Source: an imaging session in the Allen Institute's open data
# What visual cortex does when a picture goes away

For an hour a mouse watched photographs flash on and off, and some of the most distinctive activity in its visual cortex came while the screen was blank. One set of excitatory neurons fired when a particular photograph vanished. These cells were about as selective as those that fired when it appeared, and they formed their largest share of the responsive cells at the same depth in two visual areas. A second, smaller set grew steadily more active through each gap between pictures. When the hour ended, a few dozen cells broke into activity that was strongest for half a minute and lingered longer in some.

These are three responses to the end of a stimulus, on scales of a tenth of a second, a second and tens of seconds. All measurements below come from one session in one animal.

## The circuit and the experiment

Primary visual cortex (V1) receives the eye's signals through the thalamus and exchanges dense connections with its neighbour, the lateromedial area (LM). Excitatory neurons carry the output of both areas. Local inhibitory cells, which were invisible here, regulate how much they fire.

The mouse was a male of six and a half months whose excitatory neurons made the calcium indicator GCaMP6f. A two-photon microscope followed 1,020 usable cells about 11 times a second. Of these, 605 lay in V1, at 75, 175 and 340 µm below the surface, and 415 lay in LM, at 75, 175, 275 and 345 µm. Activity is given as the percentage by which a cell brightened above its resting fluorescence.

The animal had been trained to report picture changes for water, but on this day it only watched and earned nothing. The eight photographs were still fairly new, having been seen in just one earlier session. Each flash lasted 0.25 s and was followed by 0.5 s of grey. A picture typically repeated about a dozen times before another replaced it, giving 348 changes, and 220 flashes were left out without warning. Five minutes of grey preceded and followed the hour, and a 30-second film then played ten times. The mouse was free to run on a disc and did so for 9% of the picture hour.

The ordinary response was in place. In all, 409 cells (40%) reliably brightened by at least 5% when some picture appeared, and 248 of these onset cells did so for only one picture. The count falls to about 280 after full removal of the signal from the surrounding mesh of axons and dendrites, the neuropil. The population identified the picture on 99.5% of held-out flashes.

## Some cells report which picture has just vanished

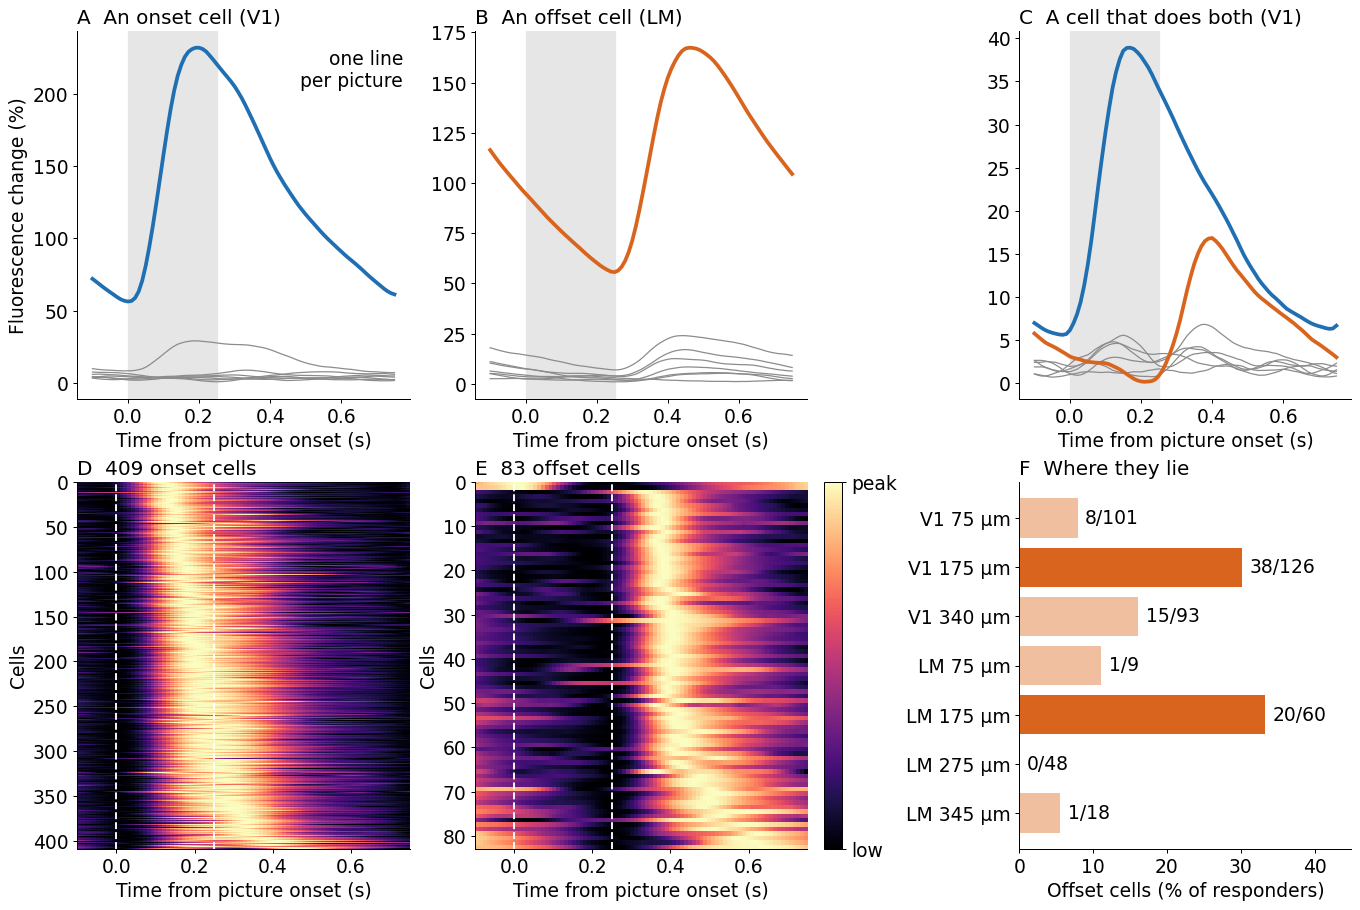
Eighty-three cells, 8% of the total, brightened by at least 5% after a picture ended. Shading and dashed lines in the figure mark the picture. The offset cell in panel B shows no rise while its preferred picture is on the screen; the falling line is the remains of its response to the previous flash. It fires as the grey returns. The two strongest offset cells, both in V1, rose by about 185%. The typical one rose by 10%, close to the 12% of the typical onset cell.

Their timing points to the disappearance as the trigger. Onset cells reached half their peak about 0.1 s after the picture appeared. Offset cells reached it at 0.33 s, which is 0.08 s after the picture left. When a flash was omitted, the offset response was missing too.

These cells were selective. Fifty-four of the 83 responded to the end of only one picture. On held-out flashes, the second-best picture gave 32% of the best response, against 34% in onset cells. The offset cells alone identified the vanished picture on 80% of flashes, or about 70% without those that also responded at onset. Chance is 12.5%, and 83 onset cells achieved 93%. During an omitted flash the offset readout fell to 12%, so these responses did not replay the expected picture.

Onset and offset were not strictly separate cell classes. Thirty-seven cells did both. Only four of them preferred the same picture for the two events, about what chance would give, although a large onset response can hide an offset response to the same picture. The cell in panel C signals the arrival of one photograph and the departure of another.

Nearly all the offset responses belonged to the cell bodies. Of the 83, 81 remained after full removal of the neuropil signal. No cell qualified when flash times were scrambled.

The likely mechanism, untested here, is simple. Many visual cortical neurons are known to prefer a particular arrangement of light and dark. When a photograph gives way to grey, each dark patch brightens and each bright patch darkens, so the cell briefly receives something like the photograph's negative. A cell whose preferred pattern matches that negative should fire at offset, and its favourite onset picture should usually be a different one. Rebound from picture-specific inhibition could do the same. Because every flash had the same length, a response with a fixed long delay also remains possible.

## Offset cells are most prominent at 175 µm

At 175 µm, offset cells made up 30% of picture-responsive cells in V1 (38 of 126) and 33% in LM (20 of 60). Across the other five planes they made up 9% (25 of 269). The sharpest contrast was within LM, where none of the 48 responsive cells at 275 µm qualified, although that plane lay only 100 µm deeper and was scanned at the same instant. Part of the difference arises because onset cells were scarcer at 175 µm. Counted against all recorded cells, offset cells were twice as common there as in the other planes together, 11% against 5%, but they were just as common deep in V1, at 12%.

Cells at 175 µm were also quick. Their onset responses reached half height some 0.02 to 0.03 s sooner than elsewhere. Their average response had two separate humps, one for each edge of the flash, whereas the other planes gave a broad one with at most a small second bump.

By nominal depth these cells belong to layer 2/3. One guess is that they inherit brief responses to every change in the image from layer 4, the main target of the thalamus. Yet the LM plane at 275 µm, nominally closer to layer 4, lacked offset cells, and V1 had no usable plane at that depth. The layers were not identified anatomically, and each depth was sampled only once per area.

## A new picture boosts onsets but not offsets

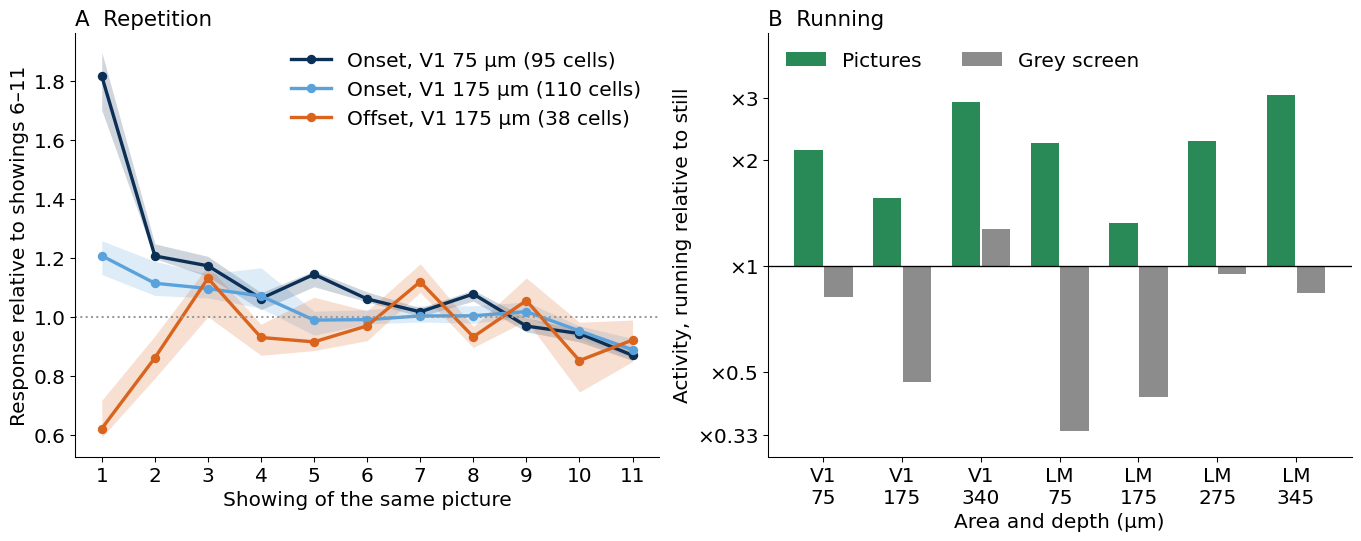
Cortical neurons are known to respond more to a new picture than to a repeated one, and they did so here without any task. With the mouse still, and allowing for calcium left over from the preceding flash, the median onset cell responded 1.3 times as strongly to the first showing as to the sixth through eleventh. The effect was largest at the top of V1. The ratio was 1.8 at 75 µm, 1.2 at 175 µm and 1.1 at 340 µm. At the top, most of the advantage was gone by the second showing (panel A). Estimates based on inferred firing gave larger ratios, 2.0 overall, and again put the top of V1 first.

Offset responses had no such advantage, with a median ratio of 0.9. In V1 at 175 µm they actually grew with repetition. The first disappearance evoked only about 0.6 of the later response, or up to 0.8 in stricter tests on held-out flashes, and full strength arrived by the third. Offset cells at the same depth in LM showed no clear change either way, so the growth may be local.

In that V1 plane the contrast held inside single neurons. Among all 37 cells with both responses, the ratio was 1.14 for onset and 0.80 for offset, a difference that came almost entirely from V1 at 175 µm. General fatigue of the cell cannot easily explain that. More probably, adaptation acts on particular inputs. The pathway driven by a picture weakens with use, and any inhibition it recruits weakens with it, leaving the opposite response free to grow. This account is a hypothesis, since inhibition was not measured.

## Running amplifies vision, least of all at 175 µm

Running is known to strengthen visual responses in mice. Here it raised the median onset response 1.5-fold, and an increase appeared in each of four separate stretches of running. Depth mattered in the same way in both areas (panel B above). During the pictures, total inferred firing rose about threefold in the deepest planes and slightly more than twofold at 75 and 275 µm. At 175 µm it rose only 1.6-fold in V1 and 1.3-fold in LM. Judged by the brightening of onset cells, the top planes gained most instead, 1.7-fold, but 175 µm again came last.

On a grey screen, running brought no general increase. At 175 µm it roughly halved activity, to 0.47 of the still level in V1 and 0.42 in LM. The fall occurred in both grey periods, though it was milder in the second, at 0.7 to 0.8. Other planes gave mixed results, ranging from 0.3 to 1.3.

Running therefore acted mainly as an amplifier of visual input. Mild arousal did not do the same, for in the still mouse onset responses were equally large with a wide pupil and a narrow one. A plausible mechanism is that running increases both responsiveness and background inhibition, so that driven cells gain while undriven ones fall quiet. During running the eyes also moved and the brain shifted by a few micrometres, which makes the exact ratios uncertain, but a shift of the brain would hardly reverse its effect according to what was on the screen.

## The resting cortex adds a late wave

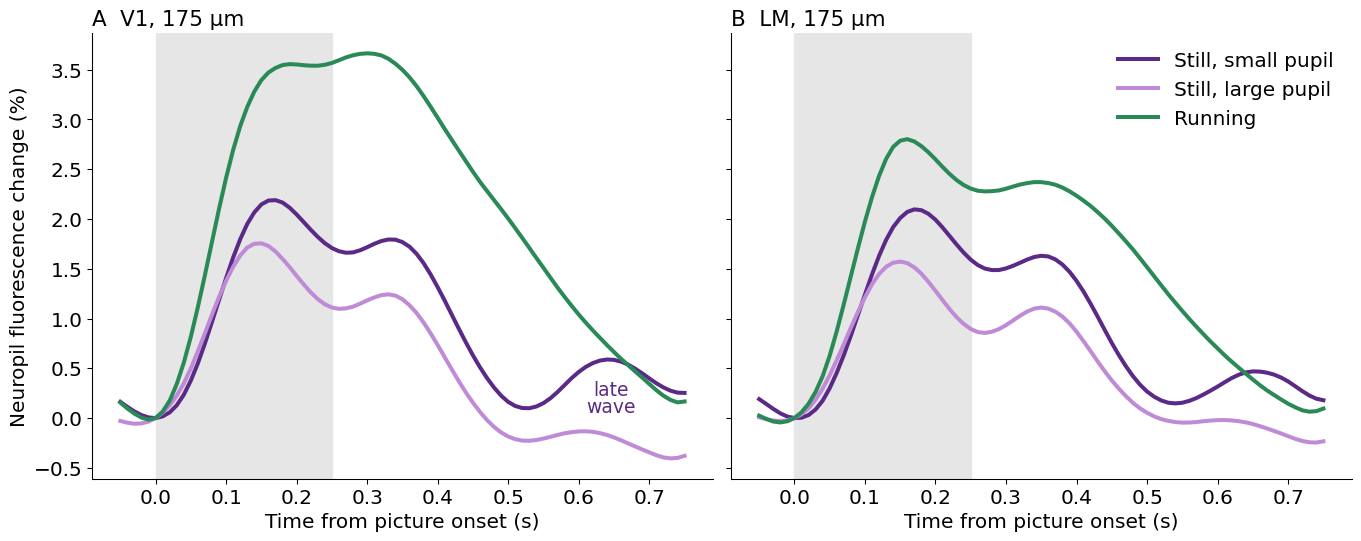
The neuropil pools the activity of many axons and dendrites. At 175 µm in the still mouse it peaked about 0.16 s after the picture appeared and again at 0.33 s, just after the picture left. It then peaked a third time at 0.64 s, when the screen had been blank for almost 0.4 s.

This late wave was small, but it appeared in all seven planes and depended on the animal's state. In V1 at 175 µm it stood 0.41% above the neighbouring troughs when the pupil was in its narrowest third, and 0.13% when the pupil was in its widest third. The same dependence held early, midway and late in the hour. The wave could not be seen during running, though the larger response then might have hidden it. It did not follow omitted flashes, and no brain movement accompanied it. It largely vanished from cell bodies once their neuropil was fully removed, so it reflects diffuse activity and cannot be assigned to particular cells.

The 0.3 s spacing suggests one cycle of a slow rhythm. Visual stimuli are known to evoke oscillations of 3 to 5 Hz in mouse V1, and familiarity promotes similar ones (Journal of Neuroscience, 2021, PMC8018737). A rebound in the loop between thalamus and cortex is a reasonable guess at the source. The match is imperfect, however. That paper cites earlier work in which the oscillation was larger in immobile mice but about equally likely at high and low arousal, and here no further cycle was evident when an omission left room for one.

## A few cells climb through the gap between pictures

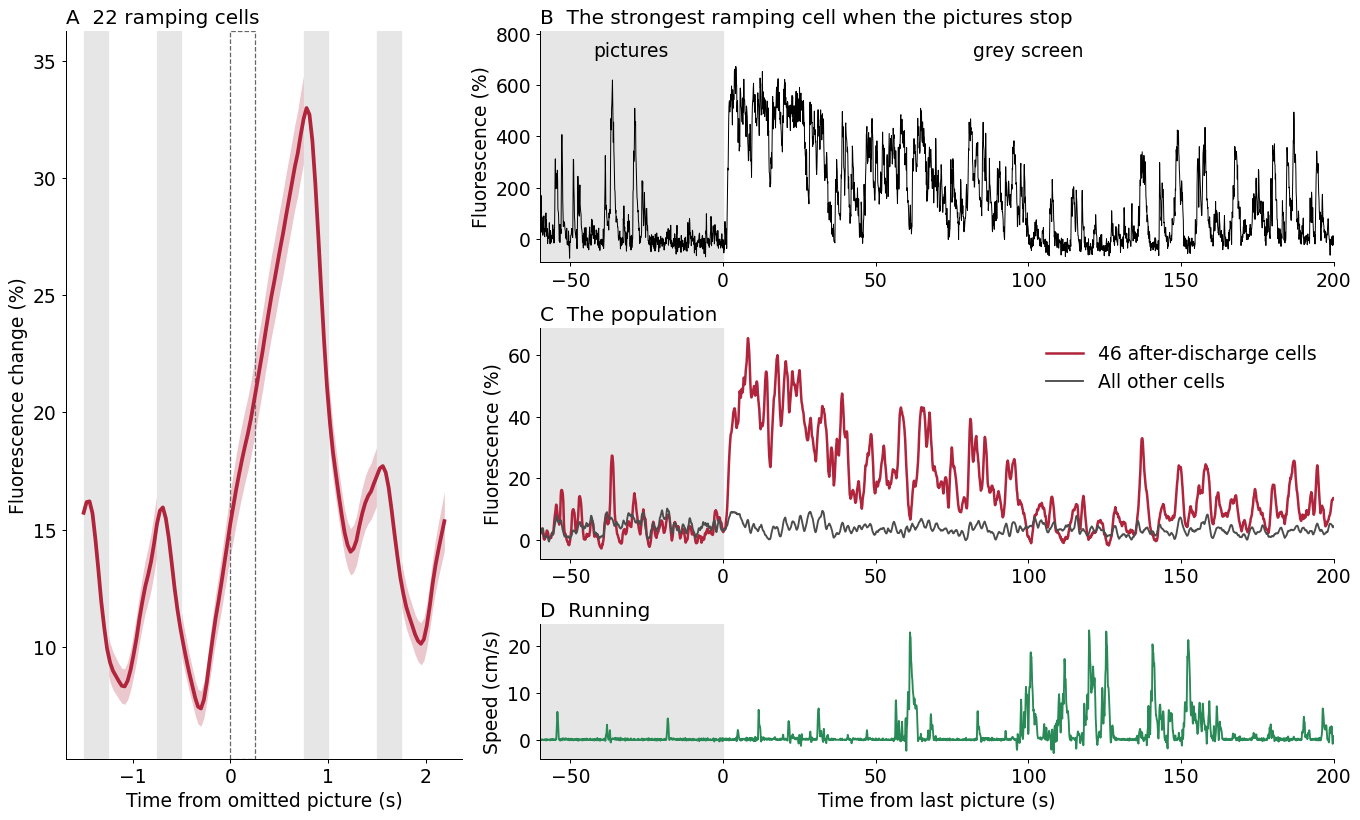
Most cells simply faded when a flash was left out. Twenty-two, or 2%, became more active, by a median of 11%. They were scattered over all seven planes, and none was an offset cell. Their behaviour was repeatable: all 15 cells that qualified on half of the omissions also rose on the other half.

Their time course argues against surprise (panel A, where the dashed box marks the missing picture). They began to rise about 0.2 s after each picture ended, and all 22 were already climbing before the next was due, a few only slightly. Ordinarily the next flash cut the climb short. When that flash was missing, their average continued upward with no visible step until a picture finally arrived. Unlike offset cells, they showed little preference for which picture had come before.

These cells behave as though any picture inhibits them and they recover gradually afterwards. Electrical recordings in the same task likewise found that visual cortical neurons ramp through an omission without interruption (Science Advances, 2025, PMC12094227). Similar ramps occur in untrained mice, which suggests that they need no learned prediction (Science Advances, 2026, PMC13496207). Inhibitory VIP neurons are also known to ramp during omissions among familiar pictures (eLife, 2020, PMC7043888). This session shows the pattern in a small minority of excitatory cells, with barely familiar pictures and no reward at stake.

## Some cells overshoot when the hour ends

After the last picture, no further flash came to interrupt the ramping cells. They had averaged 12% above rest during the hour, and they averaged 62% within the first few seconds of grey, although the typical cell reached only about 20%. Twenty of the 22 overshot their own level on the grey screen at the start of the session. In the second half minute only half still did, and after about two minutes their average had settled at that opening level, 24%.

The most extreme was a neuron 75 µm deep in V1 (panel B). It switched on 1.4 s after the last picture and averaged about 470% above rest for the next half minute. It spent 90% of the first 90 seconds at more than double its resting brightness. It had done so for only 8% of the picture hour and 6% of the opening grey period.

The discharge reached beyond the ramping cells. Forty-six neurons, spread over every plane and including seven of the ramping cells, were clearly more active in the first grey minute than in any minute of the preceding hour. A typical still minute during the pictures set such a record for four cells, and never for more than 21; the start of the hour, when the mouse ran, did so for 59. Grey itself may account for a good part of the count, since the first still minute of the opening grey screen set the same record for about two dozen cells, mostly different ones.

The 46 cells averaged 45% above rest over the first half minute and 22% between 60 and 90 s (panel C), against 5% during the pictures and 7% while the mouse sat still on the opening grey screen. Choosing cells for their record inflates that contrast, and a few strong cells carried the average: the typical one stood at about 20% and then 9%. The ramping cells, which were identified independently, are the better evidence that what preceded the grey mattered. The rest of the population showed only a rise of a few seconds.

An afterimage of the final picture is unlikely, since hardly any of the 46 responded to it. Arousal is a more serious rival. The mouse barely moved for the first minute (panel D), but its pupil started to widen as the discharge began and grew by about a fifth. During the pictures these cells had been about twice as active with a wide pupil as with a narrow one, though they then reached only 8%.

A possible explanation is slow compensation. Cells held down by an hour of flashes may raise their excitability, or their inhibitory inputs may tire, so that they overshoot when released. The event happened only once, however, and the end of its tail near 100 s coincided with a bout of running, so its natural duration is uncertain.

## Many cells answered neither pictures nor film

More than half the cells had no clear onset or offset response, but that said little about whether they could see. The film reliably drove 326 cells, 32% of the total, and more than half showed at least a weakly repeatable response. It reliably drove 34% of the cells that ignored the photographs and 30% of those that responded to them. A response to one kind of natural scene thus did not make a response to the other more likely, although a sample limited to active cells tends to hide such a link.

That left 375 cells, 37%, with no clear response to either. They were most common at 175 µm, at 43% in V1 and 55% in LM, and rarest deep in V1, at 14%. They were not dead: 97% doubled their brightness at least once. About six in ten carried a faint flash-locked signal too small to separate from the neuropil, and 33 were ramping or after-discharge cells.

The simplest reading is that these neurons are narrowly tuned, and that eight photographs and half a minute of film missed what they prefer. Cells that never fire tend to escape detection altogether, so the true unresponsive share is probably larger. The cells that responded only at offset, more than half of the 83, add a caution of their own, since a survey confined to the time a picture is on the screen would have counted them as unresponsive too.

